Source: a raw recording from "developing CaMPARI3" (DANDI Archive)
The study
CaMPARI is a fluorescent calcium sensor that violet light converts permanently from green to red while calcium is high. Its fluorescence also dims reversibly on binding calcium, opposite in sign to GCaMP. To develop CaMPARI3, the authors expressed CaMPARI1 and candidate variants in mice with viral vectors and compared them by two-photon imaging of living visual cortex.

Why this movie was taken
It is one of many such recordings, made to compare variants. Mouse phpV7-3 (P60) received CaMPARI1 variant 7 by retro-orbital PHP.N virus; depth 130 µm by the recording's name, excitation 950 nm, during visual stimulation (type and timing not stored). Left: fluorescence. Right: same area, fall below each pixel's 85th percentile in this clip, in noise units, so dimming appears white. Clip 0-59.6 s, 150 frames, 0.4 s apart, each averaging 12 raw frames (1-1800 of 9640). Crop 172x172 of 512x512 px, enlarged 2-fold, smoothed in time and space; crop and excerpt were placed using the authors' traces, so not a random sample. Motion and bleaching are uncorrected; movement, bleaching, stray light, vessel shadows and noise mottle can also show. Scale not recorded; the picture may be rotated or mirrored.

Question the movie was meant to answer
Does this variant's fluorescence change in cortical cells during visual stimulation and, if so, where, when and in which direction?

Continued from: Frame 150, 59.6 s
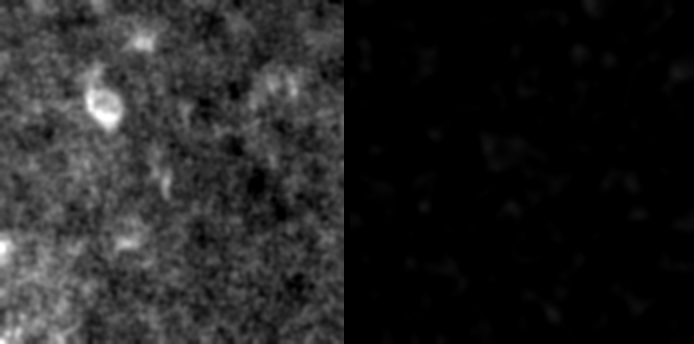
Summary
A virus made scattered cells, probably layer 2/3 neurons, express CaMPARI1 variant 7. Spikes admit calcium through voltage-gated channels. Calcium-loaded calmodulin then grips its peptide and reversibly dims the fluorescent protein until pumps and exchangers clear the calcium.

One ringed cell dominates the activity. After a weak early dimming, partly shared with a 5% brightening of the whole field at the start of the recording, it was bright and probably low in calcium by 2.4-4.0 s. It dimmed from 4.8 s, had lost about two thirds of its contrast against the neuropil at 8.8-9.2 s, then recovered. Before recovery was complete it dimmed again, less strongly, at about 12.4-14.0 s, and regained about 85% of its contrast by 19.6 s. A small third dimming peaked near 21.2 s, leaving a remnant at 22.8 s. The cell then stayed bright for about 36 s, without progressive bleaching. Repeated spiking followed by sparse firing is the likeliest explanation. The tissue did not move sideways measurably at any time; small axial shifts cannot be excluded, but would not pick out this cell.

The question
The movie answers this partly. Fluorescence does change, clearly in one cell: it dims, the direction expected for CaMPARI binding calcium. The frame at 10.0 s, just past the peak, shows dimming across the body, against almost none at 4.0 s and 59.6 s; 22.8 s shows the end of the weaker third event.

A second responder is probable. The dim cell below lost over a third of its contrast between about 6 and 10 s, with a patch over its own outline, and largely recovered by 12 s. Neuropil across the field also dimmed by 1-2% with the second and third events, which could be neuropil calcium or focus. Without stimulus times, visual drive cannot be separated from spontaneous firing, and one selected clip cannot rank the variant.

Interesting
1. The ringed cell's three dimmings begin just under 8 s apart and shrink, then stop. In related CaMPARI work gratings lasted 4 s, in eight directions repeated five times (PMC9871923); 40 presentations of 8 s would fill this recording's 321 s. Tuning to a few successive stimuli would fit, as would adaptation or a change in arousal. The sequence is fairly secure; its cause is a guess. Stimulus times, repeated trials and pupil or running records would test it.

2. The first dimming builds over about 4 s and recovers slowly. Sustained firing, slow sensor kinetics or both could cause this; the parent CaMPARI1 releases calcium slowly (PMC6202339), but this variant's rate is unknown. I am confident it is slow, but not why. Cell-attached recording with this variant, or simultaneous imaging of a spectrally distinct calcium sensor, would separate them.

3. Dimming covers the nuclear centre, while the bright process beside the body stays visible at 10.0 s. Some sensor may report nuclear calcium, and the process may hold less calcium or belong to another cell. Confidence is low, because out-of-focus cytoplasm could fill the centre. Motion-corrected volume imaging, a structural marker and nuclear-targeted or nuclear-excluded sensor would test both ideas.

